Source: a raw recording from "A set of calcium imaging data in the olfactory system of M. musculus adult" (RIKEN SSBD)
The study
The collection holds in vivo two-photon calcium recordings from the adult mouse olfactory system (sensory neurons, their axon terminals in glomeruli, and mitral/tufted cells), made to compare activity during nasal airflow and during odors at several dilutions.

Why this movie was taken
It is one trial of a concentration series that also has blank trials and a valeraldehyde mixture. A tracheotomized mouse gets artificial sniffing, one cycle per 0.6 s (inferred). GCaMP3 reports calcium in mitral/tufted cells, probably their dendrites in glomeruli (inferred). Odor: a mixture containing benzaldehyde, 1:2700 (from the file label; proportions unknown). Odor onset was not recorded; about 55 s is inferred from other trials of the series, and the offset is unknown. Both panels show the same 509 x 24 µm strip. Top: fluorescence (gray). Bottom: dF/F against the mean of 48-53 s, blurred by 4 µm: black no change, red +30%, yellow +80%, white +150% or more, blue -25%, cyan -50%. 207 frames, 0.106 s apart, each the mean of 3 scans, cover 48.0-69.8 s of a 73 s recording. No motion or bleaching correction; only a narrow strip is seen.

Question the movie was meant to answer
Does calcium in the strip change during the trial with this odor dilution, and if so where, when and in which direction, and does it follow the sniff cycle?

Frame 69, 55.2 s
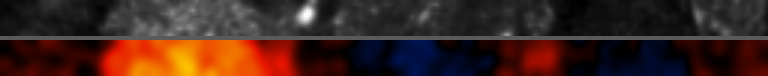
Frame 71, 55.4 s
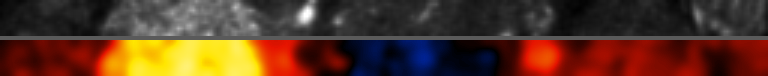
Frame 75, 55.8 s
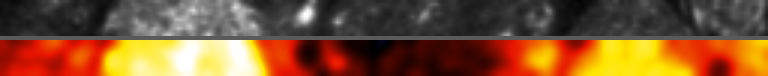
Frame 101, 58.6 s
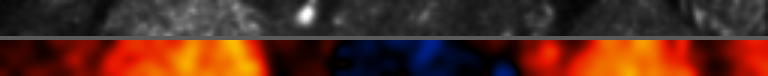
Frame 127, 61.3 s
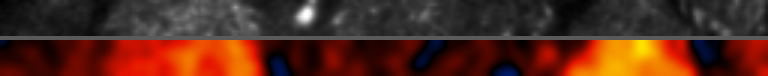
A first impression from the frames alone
The flank responds at onset and late, but falls nearly silent during the plateau while its neighbour stays strongly active. Seen: the flank rises with the broad glomerulus at 55.2-55.8 s and fades to around rest by about 58 s. It shows patches below rest at 59-62 s, when the broad glomerulus still peaks near 66-71%. It returns to about 20-24% from 62.4 s on, although the broad glomerulus is then weaker (38-59%). Scattered light or dendrites that simply mirror the broad glomerulus should be largest when that glomerulus is brightest, so the explanation in the notes does not fit well. Inference: the flank may be a separate compartment, such as juxtaglomerular or tufted dendrites, that is excited by the odor and suppressed or adapted during the plateau. A focus shift during the delivery remains an alternative.

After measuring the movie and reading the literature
Odor excites then quiets a glomerulus's flank
In one mouse, in 4 of 4 odor trials but not in the single blank, a thin zone beside a responding smell-processing unit lit up when odor arrived, fell to or below rest during the odor, and rose again afterward.

What could not be tested comes first. The cause of the effect, the cells that carry it and any change in focal depth cannot be determined from these files, and the evidence is one mouse with one trial per condition.

Mitral and tufted cells receive odor input in glomeruli, and their fluorescence also fills the space between. A dim flank, about 13 um wide, lies beside a broad, strongly responding glomerulus. In the 1:2700 trial it rises 52% at odor onset, falls to +3% in the plateau, dips briefly to -8% and returns to +25%. The broad glomerulus is at +84% when the flank is silent and +57% when it is active again. The first reader's observation is right, except that "below rest" here is only a brief dip.

Rise, fall and return occur in 4 of 4 odor trials and not in the blank, where the flank stays at +41% in the same period. The plateau is below rest in 2 of 4, at 1:900 and with valeraldehyde. The weaker benzaldehyde trials do not differ, so no dose gradient is shown.

Scattered light fails as the main cause: the flank's share of its neighbor's signal changes tenfold, and subtracting 10% of that signal keeps the sequence. Before odor the flank fluctuates with each sniff. In the plateau this modulation falls in 3 of 4 odor trials, not at 1:8100, and doubles in the blank. At 1:900 and with valeraldehyde it falls by 51% and 71% while the mean falls 13% and 16%, which a vessel shadow should not do.

Several measurements go against a simple story. The late return coincides with sideways drift (r 0.39-0.84), although the trial with most drift has the smallest return and the blank drifts without one. Below-rest signals also appear across the center in 1:8100, with lower sniff modulation there. Late sniff modulation exceeds baseline in the blank as well, and in valeraldehyde it does not. The blank has an event of its own and a rising baseline. At 1:900 a second site shows the pattern.

The best reading is a compartment with its own time course whose activity is reduced during odor. Inhibition is plausible but inferred; weaker sensory input would also do it, and glutamate imaging found suppressed mitral/tufted calcium nearly always accompanied by reduced glutamate. The flank may be processes of the broad glomerulus's cells or the edge of an airflow-responsive neighbor.

The nearest known result is odor inhibition of cells within 20 um of glomeruli, slow to start and quick to end. The sequence beside an active neighbor, with lost sniff modulation, is what remains new in the passages read. The likely source paper could not be opened. Repeats, a z-stack and sparse labelling would settle it.

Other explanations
1. Scattered light from the broad glomerulus: rejected as the main cause (about 0.03). The ratio changes about tenfold between epochs. Subtracting up to 10% of the broad signal keeps the sequence in 4 of 4 odor trials; the needed fraction is uncertain because the left gap has its own response.
2. Focus shift or drift: not excluded for the late return (about 0.1), unlikely for the plateau fall (about 0.05), which is under way by 57 s, before the main movie's drift near 60 s. Registration keeps the pattern. Width of the bright profile varies little (13.0-13.6 px in main) but is a coarse test, and its peak is clipped.
3. Vessel shadow: unlikely (about 0.05). Absorption should scale mean and modulation alike. In Val the mean falls 16% and modulation 71%; in 1:900 13% and 51%. Unremoved offset cannot explain it: the darkest pixel is only 1-4% of flank brightness, unless the display clipped it.
4. Adaptation or reduced sensory input: open (about 0.3). It can explain falling to or below an airflow-driven baseline; nothing here separates it from inhibition.
5. Cells of the broad glomerulus, with stronger inhibition outside the tuft: open (about 0.3). The broad glomerulus itself dips and rebounds in 1:900 (+31%, then +86%). A static threshold alone fails.
6. Edge of another, airflow-responsive glomerulus: open (about 0.35).
7. Inhibition tracking the right-hand glomerulus: flank = a*broad - b*right gives R2 0.80, 0.88, 0.97 in Bz trials but 0.26 in Val; post hoc, not general.
(4 can combine with 5 or 6.)

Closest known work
NEAREST, PMC3578271 (passages opened): juxtaglomerular cells and glomeruli with ON, OFF and INHIBITED odor responses. Inhibition has a slow onset and quick return at odor end, reflects suppressed ongoing firing, and lies within 20 um of a glomerular border; some ON cells become INHIBITED at higher concentration. Same: position, slow onset and quick end. Left as new, in the passages read: excitation, suppression and return in one flank set against its own active neighbor, with loss of sniff-locked modulation in 3 of 4 trials.
PMC11908152 (passages opened): M/T glomeruli whose responses rise then fall with concentration, explained by growing inhibition. Differs: whole glomeruli; no such within-trial sequence in the passages read.
PMC8059884 (passages opened): excitatory-then-suppressive glutamate responses in 3.5% of glomerulus-odor pairs; MT calcium suppression nearly always accompanied by reduced glutamate input, which weakens the inhibition reading.
PMC13116878 (passages opened): basal glomerular activity is partly airflow driven. No flank.
PMC6597857 (abstract only): inhalation-linked dynamics compared across bulb cell classes.

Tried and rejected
Registration does not remove the effect. Scatter subtraction keeps it in 4 of 4 odor trials. Motion predicts a sniff amplitude of only 0.002-0.003. No repeated frames; about 0.05% of pixels saturated. Subtracting the center keeps onset-fall-return in 1:8100, 1:2700 and 1:900, but in 1:8100 the plateau stays at +18%, and in Val there is no late return above rest (-2%) because the center itself rises there. The right-glomerulus model fails for Val. Matched broad levels could not be tested in 1:2700 or 1:8100, and were unequal in 1:900 and Val. Texture sharpness varies with activity and was not usable as a focus measure. Withdrawn from my first draft: a dose-graded effect, and a late sniff boost as an odor after-effect.
PROCESSING: each frame averages 3 scans, about 5.7 frames per sniff, which lowers sniff amplitude equally in all epochs and cannot make the sequence. The gray panel is 8-bit, lightly smoothed and gamma-corrected (inverted here). Baseline choice sets the zero and so "below rest", not the order of levels. The excerpt ends at 69.8 s, so the end of the late return is unseen. The narrow strip hides what lies above and below.

